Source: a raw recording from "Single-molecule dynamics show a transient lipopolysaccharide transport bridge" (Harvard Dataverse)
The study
The authors film single dye-labelled subunits (LptA, B, C, D or E) of the machine that carries lipopolysaccharide from the inner to the outer membrane, in bacteria inferred to be live Escherichia coli.

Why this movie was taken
It is one of an arabinose series (labels 0, 1, 5, 15, 30; concentrations unknown) inducing LptC(G153R), a mutant with disrupted binding to LptA. This is label 5; the meaning of "43min" in the file name is not stated. Yellow to white is labelled LptC, an inner-membrane-anchored subunit (tag and dye unknown), seen by TIRF, which lights only the cell side next to the coverslip. Blue is one inverted phase-contrast still from about 32 s earlier, repeated in every frame: it cannot show change and may be offset. Single panel; 150 frames, 0.10 s apart, 0 to 15.2 s, the start of a 51 s recording; no stimulus recorded. The 30.7 µm crop (0.080 µm per pixel) was chosen for many spots, smoothed and background-subtracted, with fixed contrast and no bleach or drift correction. Brightness and counts cannot be compared between movies. Spots may bleach, blink, leave the lit zone or be dye on the glass.

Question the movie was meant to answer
How do single LptC molecules move in cells induced to make LptC(G153R)?

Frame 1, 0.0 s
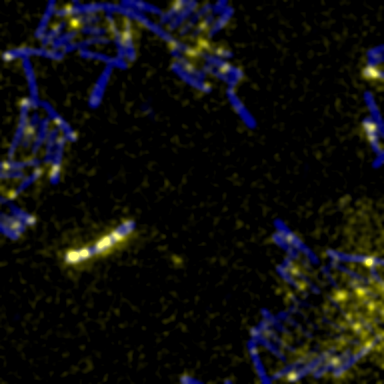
The cells are rods, presumably living *E. coli*, and the system is the Lpt machine that carries lipopolysaccharide across their envelope. Known from other work, LptB2FG uses ATP to pull lipopolysaccharide from the inner membrane and passes it to LptC, which is anchored there by one transmembrane helix. LptC hands it to LptA in the periplasm, and LptA links to LptD/E in the outer membrane, completing a bridge. LptC held in a bridge should move little, while unbridged LptC, alone or with LptB2FG, should diffuse in the inner membrane. G153R weakens the LptC–LptA joint, so the experiment asks whether LptC molecules are then freed to move. Whether the labelled copy is itself the mutant is not stated.

At this moment, LptC appears as scattered puncta in many crowded, clustered cells, some near poles, alongside dimmer, diffuse signal in the densest cluster. That haze could be fast-moving molecules blurred together, out-of-focus label or background. One isolated rod, about 6 µm long, carries several intense foci along its length; it may hold many more labelled molecules, or be a damaged cell that took up dye, so it is a poor guide to single molecules. One frame cannot separate tethered from mobile LptC.

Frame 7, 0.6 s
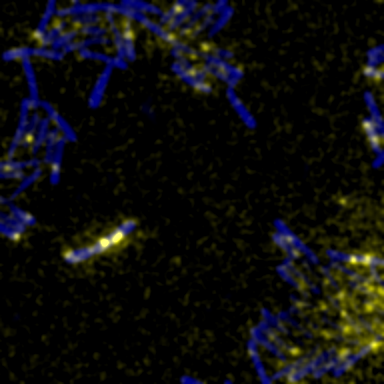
LptC is mostly mobile over these 0.6 s: most puncta do not hold their place, while a few stay put. In the crowded cells many foci move, fade or are replaced between successive 0.1 s images. An unbridged inner-membrane protein would do this: known values run from about 0.13 µm²/s for TatA to 0.4 µm²/s for a simple single-helix protein (PMC4276291), so LptC would wander roughly half to one micrometre in this time. Bleaching, blinking or slipping round the rod out of the lit zone would also remove spots, and crowding makes identities uncertain.

By contrast, one rod at the edge of the densest cluster keeps an intense focus nearly in place throughout, and a second gains strength about 1 µm along the same cell. The first could be bridge-held LptC, a cluster or dye on the glass.

In the isolated rod, the intense focus at one pole dims sharply by 0.3 s while mid-cell foci persist and rearrange, so its label is not simply frozen in place. Whether G153R causes the mobility needs the other induction levels.

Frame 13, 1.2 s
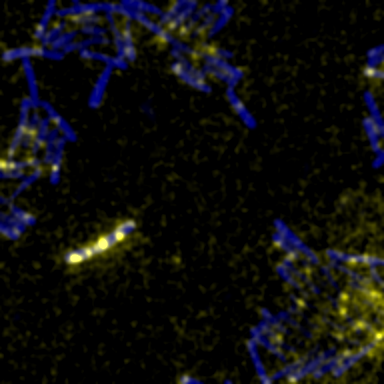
LptC again shows both behaviours, but its slow class now looks short-lived rather than permanent. In the rod edging the densest cluster, two neighbouring foci hold within a fraction of a micrometre until about 1.1 s, then both dim markedly by 1.2 s. LptC briefly held in bridges and then released would do this, as would bleaching, blinking or loss from the lit zone. Because both fade together, a shared cause such as a small shift in the cell's height is also possible.

In a rod of the left-hand group, LptC keeps a focus in one place throughout, while a neighbouring cell's focus holds until 1.0 s and then disperses. Faint spots on bare glass also persist for several images, so immobility alone does not prove tethering.

Elsewhere, LptC foci still rearrange between images, as expected of unbridged molecules. In the isolated rod, one pole regains intense signal from 1.0 s while the mid-cell foci remain, so label is probably being redistributed or recovering from a dark state.

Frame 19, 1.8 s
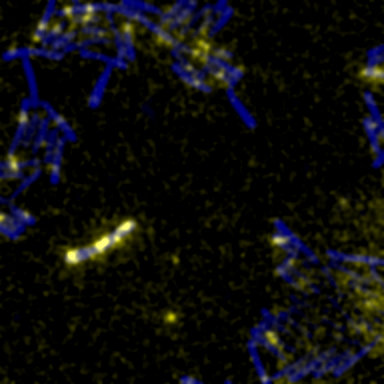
LptC remains mostly mobile, but one cell at the near corner of the densest cluster now gains a slow focus. It strengthens from about 1.5 s, peaks at 1.6 s and stays within a fraction of a micrometre while stretching by 1.8 s. LptC joining a bridge, or confined near a pole, could do this, as could a molecule entering the lit zone or leaving a dark state. The stretching fits restricted motion better than rigid attachment, though two molecules may overlap.

In the left-hand group, the long-held focus near one rod's pole dims by about a third but stays lit in place, so this dwell has not ended. Another intense focus disappears around 1.5 s and one appears roughly 0.7 µm away, plausible for a single diffusing LptC but not proof of identity.

Deep in the densest cluster, foci and haze fade together while the upper cells gain foci. Bleaching or a local height change is likelier than coordinated LptC release. The bare-glass spot seen faintly at 0.8–1.0 s returns to the same place at 1.8 s, so fixed label without a cell can go dark and light up again.

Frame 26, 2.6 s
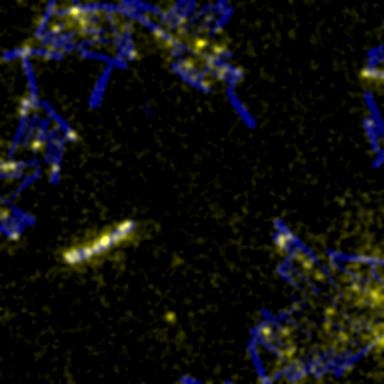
LptC now shows brief pauses inside the densest cluster, where several foci emerge after the earlier dim spell. From 2.2 s, one LptC focus holds its place for three images, then is gone by 2.6 s, when a weaker focus lies about 1.2 µm away. This could be LptC released from a bridge and diffusing, but in such crowding it could equally be a second molecule. A nearby focus stays put through 2.6 s despite dimming at 2.4 s.

This recovery makes permanent bleaching a poor sole explanation for the earlier fading. Height changes, dark states or label entering the lit zone remain possible.

LptC also stays slow near one pole of a rod in the left-hand group, while other foci there come and go. At the cluster's near corner, the focus that appeared at 1.5 s stays lit and from 2.1–2.2 s is joined by another about 0.9 µm away, perhaps in an adjoining cell. The spot on bare glass dims at 2.1 s and returns in place, so flicker alone does not show LptC moving or unbinding.

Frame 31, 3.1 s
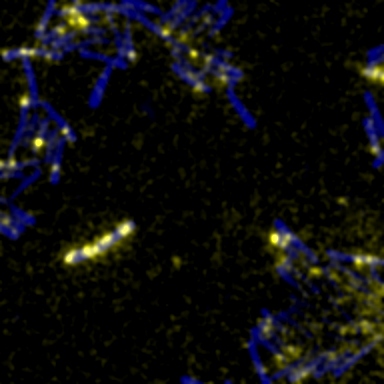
LptC's slow foci dim without clearly leaving their sites. In a cell at the densest cluster's other corner, about 7 µm from the near-corner cell, one focus holds its place from 2.6 to 2.9 s, then loses more than half its signal in one image at 3.0 s, yet faint signal stays within about 0.3 µm. Partial loss in place suits one of two dyes bleaching, or a dye blinking, better than LptC leaving a bridge and diffusing off. The bare-glass spot, where no bridge exists, likewise fades out by 2.8 s, so disappearance cannot be read as unbinding.

Other LptC stays slow. In the left-hand group, one focus keeps within about 0.2 µm while strengthening by 3.0 s, and another persists near a rod's pole. These could be bridge-held or clustered.

New signal also arrives. A rod along the densest cluster's edge gains foci from 2.8 s that linger and shift. The near-corner focus, lit since about 1.5 s, brightens at 3.1 s and moves about 0.3 µm toward the rod's end, probably through a second molecule overlapping it or dye recovering from a dark state.

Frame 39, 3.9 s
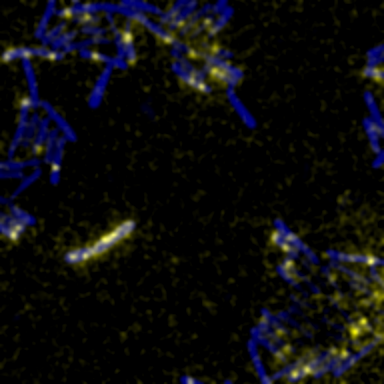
LptC at the bright rod end beside the densest cluster weakens over several images almost in place. The focus stays intense to 3.2 s, then loses strength gradually, with its steepest drop at 3.8 s. Bleaching or lost overlap of several molecules fits this better than escape. The weaker foci beside it are not its fragments: one about 1.2 µm away, probably in the adjoining cell, has held within about 0.3 µm since 2.1–2.2 s, and another strengthens at 3.8–3.9 s.

Other LptC dwells continue. Deep in the cluster, one focus keeps within about 0.2 µm from 3.4 to 3.8 s, and a second appears about 1 µm away at 3.9 s. In the rod along the cluster's edge, signal alternates between two sites 1 µm apart. Both are occupied at 3.5 s, so a single hopping LptC cannot explain them; afterwards only one site persists.

In the left-hand group, a strong focus moves about 0.7 µm between 3.1 and 3.4 s, then keeps that place to 3.8 s while dimming. One LptC diffusing and slowing again would do this, and its unbroken path makes replacement less likely. The isolated rod's polar foci fade into more even label.

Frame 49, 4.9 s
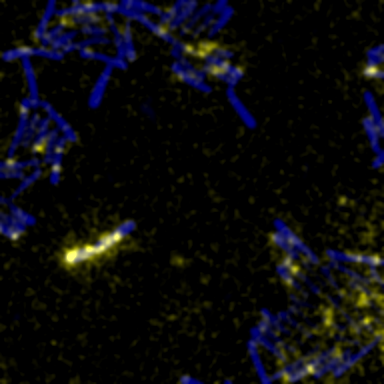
LptC in the rod along the densest cluster's edge alternates between holding and moving. One focus keeps its place to about 4.2 s, lies roughly 0.5 µm farther along the cell by 4.4 s, then stays there to 4.9 s. If this is one molecule, unbridged diffusion could carry it that far between two slow spells, though replacement by a second LptC also fits. In the left-hand group, the focus near one rod's end holds throughout, as it has since the start, so its dwell is now nearly 5 s. Stillness that long makes a cluster or stuck dye likelier. In the group above it, another focus stays within about 0.2 µm until 4.5 s and is gone one image later, a clean dwell of at least half a second that fits a bridge followed by bleaching or release.

In the isolated rod, one pole brightens strongly from 4.4 s while the opposite end dims by 4.9 s. An inner-membrane protein could not cross 6 µm so quickly, so my earlier suggestion of redistribution along this cell now looks weaker. The rod rocking within the TIRF field is likelier, though fast-diffusing soluble label or dye recovery remains possible.

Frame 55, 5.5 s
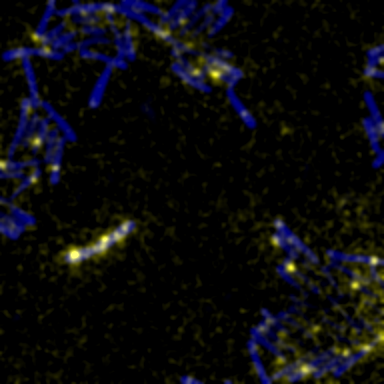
LptC's slow class persists and in one place shows limited movement rather than rigid immobility. In a cell just inside the densest cluster's near corner, about 2.6 µm from the rod end described earlier, a focus stays within about 0.3 µm throughout, draws out at 5.2–5.4 s, then becomes compact again by 5.5 s. Tethering to a bridge with some play, or confinement near a pole, would do this. A second LptC briefly alongside fits equally well. One rod on the same cluster's border also keeps a focus for the full 0.6 s. The focus near a rod's end in the left-hand group stays lit at its usual strength, extending its dwell to 5.5 s, which suits stuck dye or a cluster better than a single bridge-held LptC.

Deeper in the cluster, LptC foci vanish by 5.2 s. Another appears abruptly at 5.4 s and holds for two images, so entry into the lit zone or dye recovery is likelier than slow assembly.

In the isolated rod, the far end regains label as the intense pole and surrounding haze weaken, consistent with rocking, but not proof.

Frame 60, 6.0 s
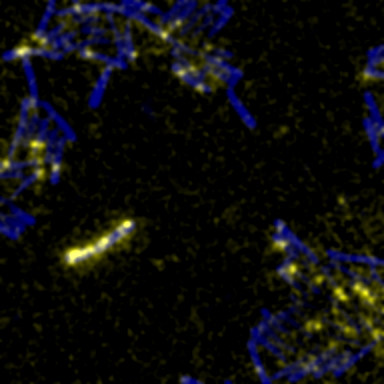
LptC's slow class shows both an abrupt loss and an apparent return in place. In the border rod of the densest cluster, a focus holds to 5.8 s, then is missing from 5.9 s, which fits release from a bridge but equally bleaching or blinking. In the near-corner cell, the focus fades by 5.8 s and regains strength by 6.0 s within about 0.2 µm of its old site. A held LptC with a blinking dye, or slight height changes, would do this. A second molecule arriving there remains possible, so a lost focus need not mean unbinding.

Deeper in that cluster, the focus that appeared at 5.4 s stays nearly in place. A neighbour strengthens at 5.8 s and holds, and both become drawn out or multi-lobed by 6.0 s, probably as other LptC molecules overlap in crowded cells.

The isolated rod now brightens at both ends, so my see-saw rocking explanation is insufficient; whole-cell height change or dye recovery fits better.

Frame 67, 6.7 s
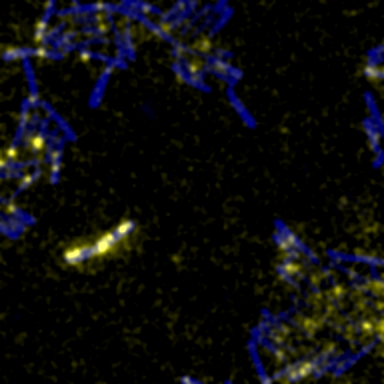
LptC's slow class is unusually clear in this interval. In the left-hand group, a focus at one site since 5.4 s keeps within about 0.2 µm to 6.7 s, a dwell of at least 1.3 s, as LptC held in a bridge or cluster would.

Deep in the densest cluster, the drawn-out signal resolves into two sites about 2 µm apart. LptC at one holds to 6.5 s, then is lost by 6.6 s. At the other it almost disappears at 6.2 s, recovers in place and peaks at 6.6 s, supporting a held molecule whose dye blinks, though replacement by a second LptC remains possible. A focus just inside the cluster's near corner also dips at 6.2–6.3 s and returns, while the rod end at that corner is at its most intense at 6.2 s, so a height change of the whole cluster is unlikely.

Around these sites, weaker foci keep rearranging within haze, as expected of mobile LptC. The bare-glass spot lights up again in its old place from about 6.1 to 6.5 s and vanishes, so a dwell of this length is not by itself evidence of a bridge.

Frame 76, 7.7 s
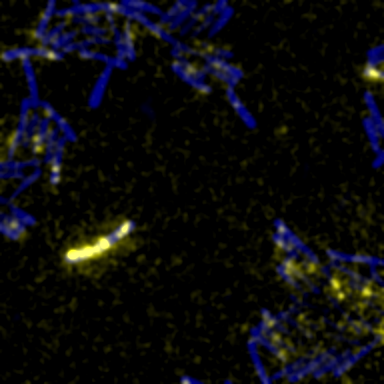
LptC in the left-hand group now separates into two foci, which revises my reading of one steadily held molecule. The signal draws out at 6.8–6.9 s, and from 6.9 s a stronger focus lies about 0.4 µm to one side of the old site and a weaker one about 0.5 µm to the other. Both stay lit, about 1 µm apart, to 7.5 s and weaken by 7.7 s. A single LptC hopping between two sites cannot explain this. Two molecules that overlapped and then parted fit, or a second LptC arriving as the first shifted.

In the densest cluster, two foci about 1 µm apart hold from 6.9 to 7.1 s and then weaken separately. Beside them, LptC signal at another site is lost at 7.3 s, returns elongated at 7.5 s and resolves into two foci by 7.7 s, so this return probably involves more than one blinking molecule. Several LptC foci also line up over about 3 µm by 7.1 s, then disperse, as expected of mobile molecules.

In a cell at the far margin of the field, a focus lights up at 6.8 s and holds within about 0.3 µm to 7.7 s.

The isolated rod's ends brighten in opposition again, so rocking regains some support.

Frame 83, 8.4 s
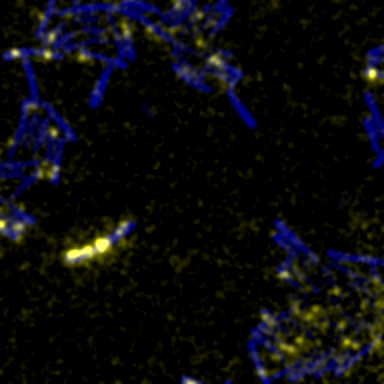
LptC's slow class is clearest in the cell at the far margin of the field, opposite the left-hand group. Its intense focus, lit since about 6.8 s, keeps within about 0.1 µm from 7.8 to 8.4 s, far less than an unbridged inner-membrane protein should wander in that time. Bridge-held LptC fits, but so does a cluster or stuck dye.

In the densest cluster, the two foci that resolved by 7.7 s both hold, about 1 µm apart, until 8.0 s, supporting two molecules rather than one blinking. By 8.2 s only one remains, about 0.3 µm from the stronger focus's old site and toward its lost neighbour; it stays until 8.3 s and weakens by 8.4 s. One LptC may have shifted between two restricted sites while the other bleached or left, though a replacement is possible.

Deeper cells gain many foci from 8.2 s as rods at the cluster's tip lose theirs. Opposite changes in different cells suit local height differences or independent LptC arrivals and losses, not coordinated release.

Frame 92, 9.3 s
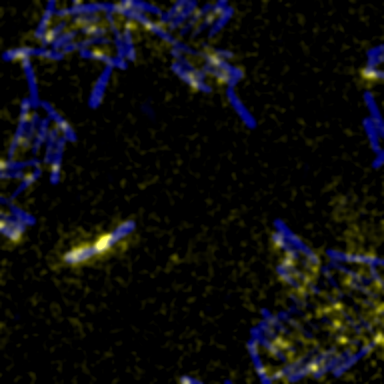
LptC keeps its slow class, but its clearest dwell loosens. In the far-margin cell, the focus dips at 8.6 s, recovers in place, then elongates at 9.0 s and weakens by 9.3 s, staying within about 0.3 µm. Having held for about 2.5 s since 6.8 s, it probably marks LptC in a bridge or cluster with some play. The recovery fits blinking or overlapping molecules, and the fading could be bleaching.

In the rod along the densest cluster's edge, LptC appears at 8.6 s, almost disappears at 8.8 s and returns to the same site until 9.2 s, before spreading and dimming. Another focus near a pole at the cluster's tip persists from 8.6 s within about 0.4 µm. Deeper in, two intense foci seen at 8.8 s are gone by 9.0 s, as mobile or blinking LptC would be.

The isolated rod dims at both ends while its mid-cell focus endures, so rocking alone is again insufficient; bleaching or tilting plus a height change remains possible.

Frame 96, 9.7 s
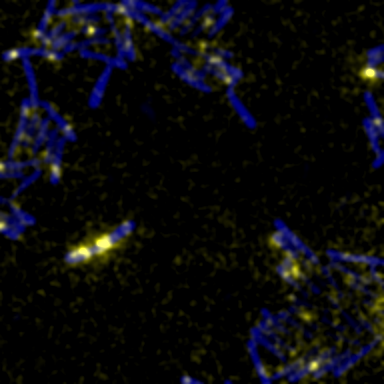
LptC's clearest slow focus recovers: in the far-margin cell it strengthens from 9.4 s and is intense by 9.6 s, within about 0.1–0.2 µm of its earlier site. Permanent bleaching therefore cannot explain the fading I noted at 9.3 s. A blinking dye on held LptC, a small height change or a cluster fits better, although replacement is possible. If it is the same label, the dwell now approaches 3 s. A rod bordering the densest cluster also keeps a focus in place throughout.

Deeper in that cluster, LptC at one site dims at 9.4 s, recovers and holds until 9.6 s, then is gone by 9.7 s, through release, bleaching or blinking. Neighbouring foci last only an image or two. At the cluster's tip, signal shifts roughly 0.9 µm by 9.5 s, pauses to 9.6 s, then separates into two lobes about 0.7 µm apart, probably several mobile LptC molecules overlapping.

The isolated rod keeps its mid-cell focus and gains another toward one pole, so steady bleaching alone does not explain its earlier dimming.

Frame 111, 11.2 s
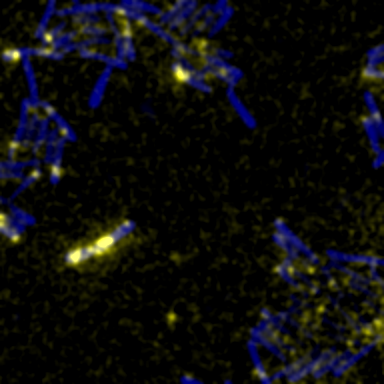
LptC's clearest dwell winds down. The far-margin cell's focus stays intense to 10.0 s, widening into two foci about 0.6 µm apart at 9.8–9.9 s, then weakens at 10.2 s and leaves only faint signal near the same site. Counting from 6.8 s, that is about 3.4 s if it is one label, but the widening shows that a second molecule was present by the end. Bleaching, a dark state or departure could each explain the fading.

LptC takes up new slow sites elsewhere. In the group between the far-margin and left-hand cells, a focus keeps within about 0.2 µm from 10.3 to 10.6 s and dips at 10.7 s. From 10.8 s a second intense focus lies about 0.7 µm along the cell, and the pair then blurs into one elongated patch, so LptC has gathered or overlapped there rather than blinked. In the left-hand group another focus appears at 10.5 s and stays within about 0.4 µm, while the one near a rod's pole persists as before. At the densest cluster's tip, two foci about 1.8 µm apart hold to 10.4 s, then fade.

The bare-glass spot lights up again at 10.2 s, keeps within 0.1 µm and weakens by 11.2 s. Label without a bridge can therefore reproduce a 1 s dwell, so these slow foci alone cannot show whether G153R leaves LptC bridged.

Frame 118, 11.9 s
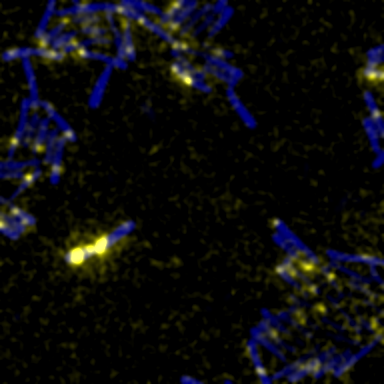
LptC signal in the group between the far-margin and left-hand cells shifts along its cell as one focus outlasts another. Two or three foci share an elongated patch from 11.3 to 11.7 s. By 11.8–11.9 s the strongest lies about 1.2 µm from where the first focus appeared at 10.3 s, while faint signal remains near that first site. Because both places are lit at once, several LptC molecules are present and one released molecule cannot explain the shift.

At the densest cluster's tip, two sites about 1 µm apart are both occupied at 11.7 s as the stronger signal changes sides, so a single hopping LptC cannot explain them either. A border rod gains a focus at 11.3 s that holds to 11.7 s, then fades. In the left-hand group, the focus that appeared at 10.5 s is still lit at 11.9 s, within about 0.4 µm, as LptC held loosely or confined would be.

The far-margin cell regains intense signal at 11.3–11.5 s within about 0.3 µm of its old site, so a blinking dye or a new molecule at a favoured place both fit. The bare-glass spot also returns in place at 11.4 s and faintly at 11.7 s, so blinking is likely even without a bridge.

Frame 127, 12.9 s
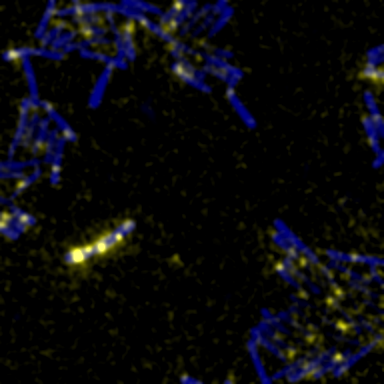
LptC's slow and mobile classes both appear in the densest cluster. Deep inside, one LptC focus keeps within about 0.4 µm from 11.9 to 12.6 s. By 12.9 s it is gone from that site, and a new pair lies roughly 1 µm away. Release and diffusion fit, but crowding allows replacement. About 2 µm away, another focus settles by 12.4 s and keeps within about 0.1 µm to 12.9 s, as bridge-held LptC would. At the cluster's tip, the intense focus breaks into weaker signals by 12.0–12.2 s, as overlapping mobile molecules would, whereas a polar focus fades in place by 12.6 s, favouring bleaching or blinking.

LptC also appears abruptly in the group above the left-hand one: a focus strong at 12.2–12.5 s dims by 12.9 s within about 0.5 µm. In the group between there and the far margin, the shifted focus weakens from 12.2 s and is nearly lost by 12.4 s, and signal returns at 12.6 s nearer its former site, consistent with more than one molecule.

In the isolated rod, one pole stays intense while mid-cell signal resolves into a chain of foci, so height change alone is insufficient; label is probably also redistributing locally or blinking.

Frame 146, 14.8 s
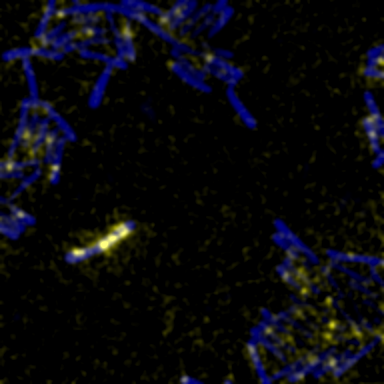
LptC's slow class appears in three places in this stretch. Deep in the densest cluster, a focus lit since 12.4 s stays within about 0.3 µm in every image to 14.8 s, far less than free diffusion allows. Near one left-hand rod's pole, a focus stays within about 0.1 µm, as it has without a gap from the start. That is as still as the bare-glass spot, so stuck dye or a fixed cluster is likelier there than a single bridge-held LptC.

Inside the same group, LptC holds within about 0.2 µm from 13.0 to 13.9 s. A second focus about 0.8 µm away is lit from 13.3 s, so the signals seen around the old site afterwards, fading by 14.5 s, belong to more than one molecule and cannot be read as one release.

The far-margin cell uses two sites about 0.7 µm apart. Signal at the old one is lost by 13.2 s, and a focus at the other then holds within about 0.1 µm to 14.1 s before fading. One LptC moving over would fit, but both sites have been lit together before. The densest cluster loses many foci at 13.5 s and regains them by 14.2 s, so bleaching alone cannot explain the loss.

The isolated rod's pole dims and recovers while mid-cell label persists, suggesting rocking or local rearrangement. G153R's contribution needs the other induction levels.

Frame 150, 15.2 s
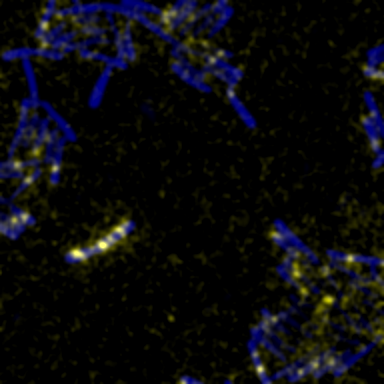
LptC keeps its slow class to the end of this excerpt. Deep in the densest cluster, one focus stays within about 0.2 µm throughout, then strengthens and broadens at 15.2 s. Bridge-held LptC joined by a passing molecule would do this. The focus lit since 12.4 s also stays in place, a dwell of 2.8 s. Two foci about 2 µm from the first persist to 15.1 s, though one shifts slightly, then give way to drawn-out signal by 15.2 s, through faster diffusion, blinking or replacement. A border rod's focus also holds and gains intensity.

Near one left-hand rod's pole, the focus that has been lit since the first image completes 15.2 s without a gap. Another, faint focus about 1.1 µm nearer the rod's end strengthens at 14.9 s, peaks at 15.0 s and is lost by 15.2 s. The first remains, so these are separate molecules, not one hopping LptC.

The bare-glass spot also lights from 15.0 s and fades by 15.2 s. The excerpt therefore shows mostly mobile LptC with some foci held for up to about 3 s, but cannot separate bridge-held LptC from clusters or stuck dye, or assign the mobile part to G153R.

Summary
The Lpt machine carries lipopolysaccharide from the inner to the outer membrane. LptC, anchored in the inner membrane, passes it to LptA, which leads to LptD/E. Known from other work, a complete bridge should hold LptC nearly still, while weakening the LptC–LptA joint should leave it free to diffuse.

LptC was mostly mobile throughout. Many foci rearranged, vanished or were replaced within 0.1–0.3 s. A minority held for about 0.5 to 3 s: in the group above the left-hand one (3.6–4.5 s, within 0.2 µm), in the left-hand group (5.4–6.8 s), in the far-margin cell (6.8–10.2 s, with dips, then 13.2–14.1 s at a second site 0.7 µm away) and deep in the densest cluster (12.4–15.2 s). One left-hand focus near a rod's pole never moved or went dark in 15.2 s; it was as still as the bare-glass spot, so it is probably stuck dye or a fixed cluster. Several apparent shifts (7.0, 11.8, 13.9 s) involved two foci lit together. The bare-glass spot went dark for seconds and returned in place, so neither stillness nor disappearance identifies a bridge. Label faded by about a quarter across the cells, and more in the densest cluster and its haze, as bleaching would do.

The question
Partly. Most LptC behaves like an inner-membrane protein diffusing at about 0.1 µm²/s, close to TatA (0.13) and slower than a simple single-helix protein (0.4 µm²/s; PMC4276291). Only about 6% of 0.6 s track segments stayed within 0.15 µm of their mean place, about what one freely diffusing population at 0.13 µm²/s would give (7% in a simulation), so a separate held population is small. Among matching movies the same measure gave 7–8% in another label-5 movie, 9% at label 1, 13% at label 30 and 24–25% in two uninduced movies. Inducing G153R thus goes with fewer held LptC molecules, as expected if the mutant leaves LptC unbridged, though not in step with dose. This is one crude measure, with one or two movies per dose and crowded cells; it is not proof of cause. Whether the labelled copy is the mutant is not stated. Bridge lifetime cannot be measured here, because blinking and crowding hide identities.

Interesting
1. LptC signal recurs at particular places. A left-hand site is lit at 2.4–3.2, 4.8–7.7 and 11.9–13.9 s, and two far-margin sites 0.7 µm apart are lit in turn and sometimes together. This could mean local enrichment of bridges, or geometry that favours illumination there. In other work, E. coli inserts new lipopolysaccharide along the cylinder and at the division site but not at the poles (PMC11898776), so stillness near a pole is weak evidence for a working bridge. Recurrence: moderately sure; cause: low. Test: map LptC with labelled LptD, against an unrelated single-helix membrane protein.

2. LptC sometimes moves and then pauses again: about 0.7 µm at 3.1–3.4 s in the left-hand group, and about 0.5 µm at 4.2–4.4 s in the border rod. This could be rebinding to a nearby bridge or confinement within a membrane patch. Low confidence, because the pauses are short and replacement fits. Test: sparser, longer-lived dye and faster imaging, with and without LptA depletion.

3. The isolated rod keeps far more label than its neighbours, with a lasting mid-cell concentration while its ends fluctuate, sometimes in opposition. It could be a damaged cell full of dye, or a cell with more LptC, possibly at a division site. The difference is clear; the cause is not. Test: a membrane-integrity stain, a division-protein marker and a dye-only control.

